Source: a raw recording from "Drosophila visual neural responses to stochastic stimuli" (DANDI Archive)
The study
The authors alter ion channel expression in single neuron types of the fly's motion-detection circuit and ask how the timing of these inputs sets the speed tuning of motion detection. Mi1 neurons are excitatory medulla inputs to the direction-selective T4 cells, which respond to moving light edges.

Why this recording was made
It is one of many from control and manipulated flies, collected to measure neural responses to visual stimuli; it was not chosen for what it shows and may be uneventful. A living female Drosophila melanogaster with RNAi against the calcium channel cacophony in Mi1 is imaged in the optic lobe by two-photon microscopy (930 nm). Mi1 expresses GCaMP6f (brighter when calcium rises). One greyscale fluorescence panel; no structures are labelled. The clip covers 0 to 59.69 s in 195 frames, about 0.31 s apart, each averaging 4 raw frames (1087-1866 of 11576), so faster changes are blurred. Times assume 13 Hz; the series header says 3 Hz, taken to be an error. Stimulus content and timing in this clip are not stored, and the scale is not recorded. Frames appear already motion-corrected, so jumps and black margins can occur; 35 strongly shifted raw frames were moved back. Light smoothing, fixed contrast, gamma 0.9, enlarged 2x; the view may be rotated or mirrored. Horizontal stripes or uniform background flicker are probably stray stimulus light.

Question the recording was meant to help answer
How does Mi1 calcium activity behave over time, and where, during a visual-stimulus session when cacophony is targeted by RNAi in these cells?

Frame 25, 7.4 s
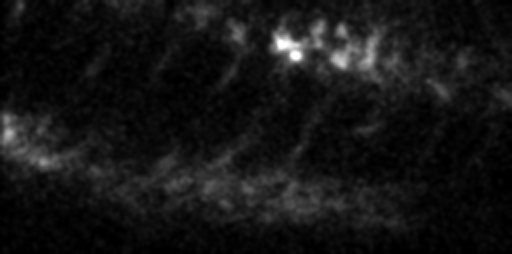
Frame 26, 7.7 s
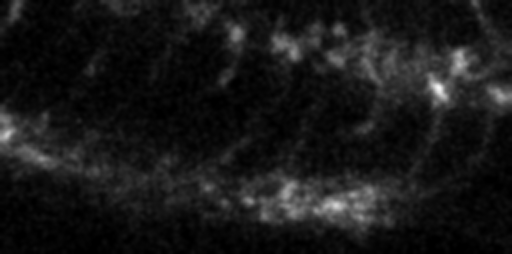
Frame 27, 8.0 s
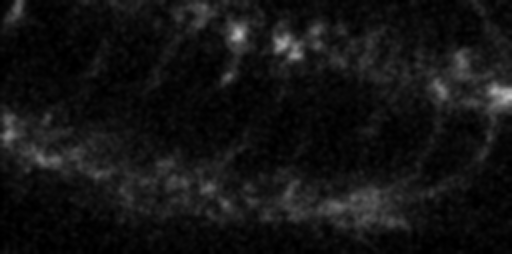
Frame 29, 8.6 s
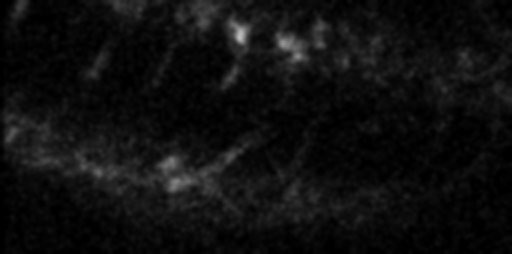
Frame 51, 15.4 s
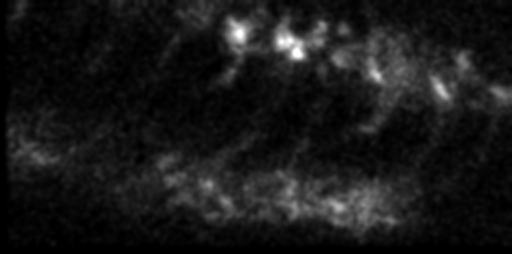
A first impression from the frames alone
The dominant lobe of the cluster changes: the smaller lobe leads early, the main lobe carries the persistent signal. Seen: the smaller lobe is as bright as or brighter than the main lobe at 4.6-4.9, 7.4, 15.4, 15.7 and 16.0 s. From about 23.7 s the main lobe is brighter at nearly every sampled time (25.5, 28.9, 32.3, 38.8 s and on to the end). Inference: the cluster may hold two Mi1 processes or cells, one responding briefly in the early waves and one entering a prolonged high-calcium state. Alternatively, one arbor has compartments that change their balance. Slow drift bringing the main lobe into the plane would also do this. The notes treat the cluster as one unit, so the brief and persistent signals may not belong to the same cell.

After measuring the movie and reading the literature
Two bright lobes change balance; focus drift suspected
In one fly, two bright spots in a visual-neuron layer go from nearly equal to about 60:100 in brightness, but they flicker together and both stay bright, so they look like parts of one unit, and slow slippage through focus is the likeliest, though unproven, cause of the shift.

The decisive test, a depth stack or calcium-independent marker, does not exist here, and one trend-free test went against my preferred cause. What follows concerns one cluster in one fly.

The bright cluster in the patchy Mi1 layer has a larger lobe, a smaller lobe where the probable axon leaves, and a third spot to the right. Its balance does change. With clipped pixels excluded, smaller-to-main brightness falls from about 0.86 in the first 23 s to about 0.62 by 34 s and stays there. The change holds at matched small-lobe brightness and scaling, clipping and added noise do not create it. Two parts of the description fail. The smaller lobe is brighter in only 13 of 65 usable early frames, some of them noise. And the persistent signal is not the main lobe's alone: main, smaller and third spots rise about 5.7, 4.1 and 4.1 fold.

The reading of one brief and one persistent cell therefore lacks support. The lobes fluctuate together (r 0.80-0.85 in 3 of 3 epochs), as does the third spot, while a neighbouring bright spot does not (0.13-0.36). Their detrended ratio behaves as noise. This suits one arbor cut in several places; ring-like sections appear in other flies. Against it, the smaller lobe follows the main one less closely in the middle epoch (r2 0.62), and co-driven neighbours could correlate too.

For the slow change, depth drift is likeliest (about 60%). Three of three oblique neurites slid 5-6 display pixels roughly along their axes while several layer spots moved 0-1, although the cluster moved 1-2 and the third spot up to 3. The ratio follows this index with time and brightness removed (r=-0.48), and within the middle epoch (rho=-0.55), where its main fall lies. But block-to-block changes do not follow drift (rho -0.35, p=0.30, n=11), nor brightness (+0.40, p=0.22); early and late frames show no clear relation; and the last drift left the ratio flat. A true compartment change remains possible (about 13%).

Processing could contribute. The excerpt is a single plane, frames average four raw ones, were smoothed, clipped and motion-corrected in x and y only; averaging hides fast lags between lobes, and correction cannot remove depth drift. Whether drift also feeds the shared persistent rise is unresolved.

In five other flies 0 of 21 testable pairs changed as much, a weak control. The source paper could not be read; its record is silent. False intensity changes from axial motion are known (PMC7318612), so nothing biological is left as new.

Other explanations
One arbor with a real compartment change in calcium: about 15%. For: the ratio changes at matched S brightness and block changes do not follow drift. Against: block changes do not follow log M either (rho +0.40, p=0.22), and log M adds almost nothing once time and drift are removed (-0.09). C and S are nearly stable (log2 change -0.11 while one of them rises 2.09 log2).
Two co-driven neighbouring cells or columns, both persistent, differing in gain: about 10%. Correlation alone cannot exclude it. Against: neighbours D and E correlate with M at 0.36-0.39 early and 0.08-0.09 late.
Two Mi1 cells, only M persistent: about 7%. For: lower S-on-M slope and mid r2. Against: S and C also rise about fourfold; fast correlation stays near 0.8.
In-plane tissue deformation or registration error: about 5%. The fit allows a common +/-3 px shift, but not a change of shape.
Display or indicator saturation: about 2%; scaling and clipping tests go against it. Noise alone: about 1%.

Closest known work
Nearest opened: PMC7318612 (passages). z-motion makes false intensity changes in structures small relative to the axial point spread and alters apparent correlations. Same: small-structure brightness set by axial displacement in single-plane two-photon imaging. Differs: mouse cortex synapses, locomotion-linked, reference volume and vessel marker; here slow drift, inferred from neurites. Left as new: nothing of biological kind, only this instance.
PMC13211874 (opened passages): Mi1 GCaMP6f responds to full-field light with a transient then a sustained plateau. Same cell and indicator; nothing found on lobe ratios or cacophony.
PMC5435463 (opened passages): Mi1 as a main T4 input; no passage seen on arbor lobes.
PMC12121936 (not opened, abstract): movement artefacts and grouping of ROIs from one neuron.
PMC6079023 (not opened, abstract): Mi1 calcium imaging in layers 8-10.

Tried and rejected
Eye-level lobe comparison: most frames from 125 on are clipped. Clipping or noise as the cause of the epoch shift: rejected by scaling tests. M-private signal in the ratio residual: none found. Local y displacement of the cluster as drift index: rho -0.62 overall and -0.43 mid, but not significant early or late. Block-to-block changes as a trend-free drift test: inconclusive, against. Automatic spot pairs as a null: few pairs, missed M/S. The claim in my first version that the ratio reached 0.6 by 31 s was too early: it is 0.72 at 30.8 s and 0.63 at 33.8 s.

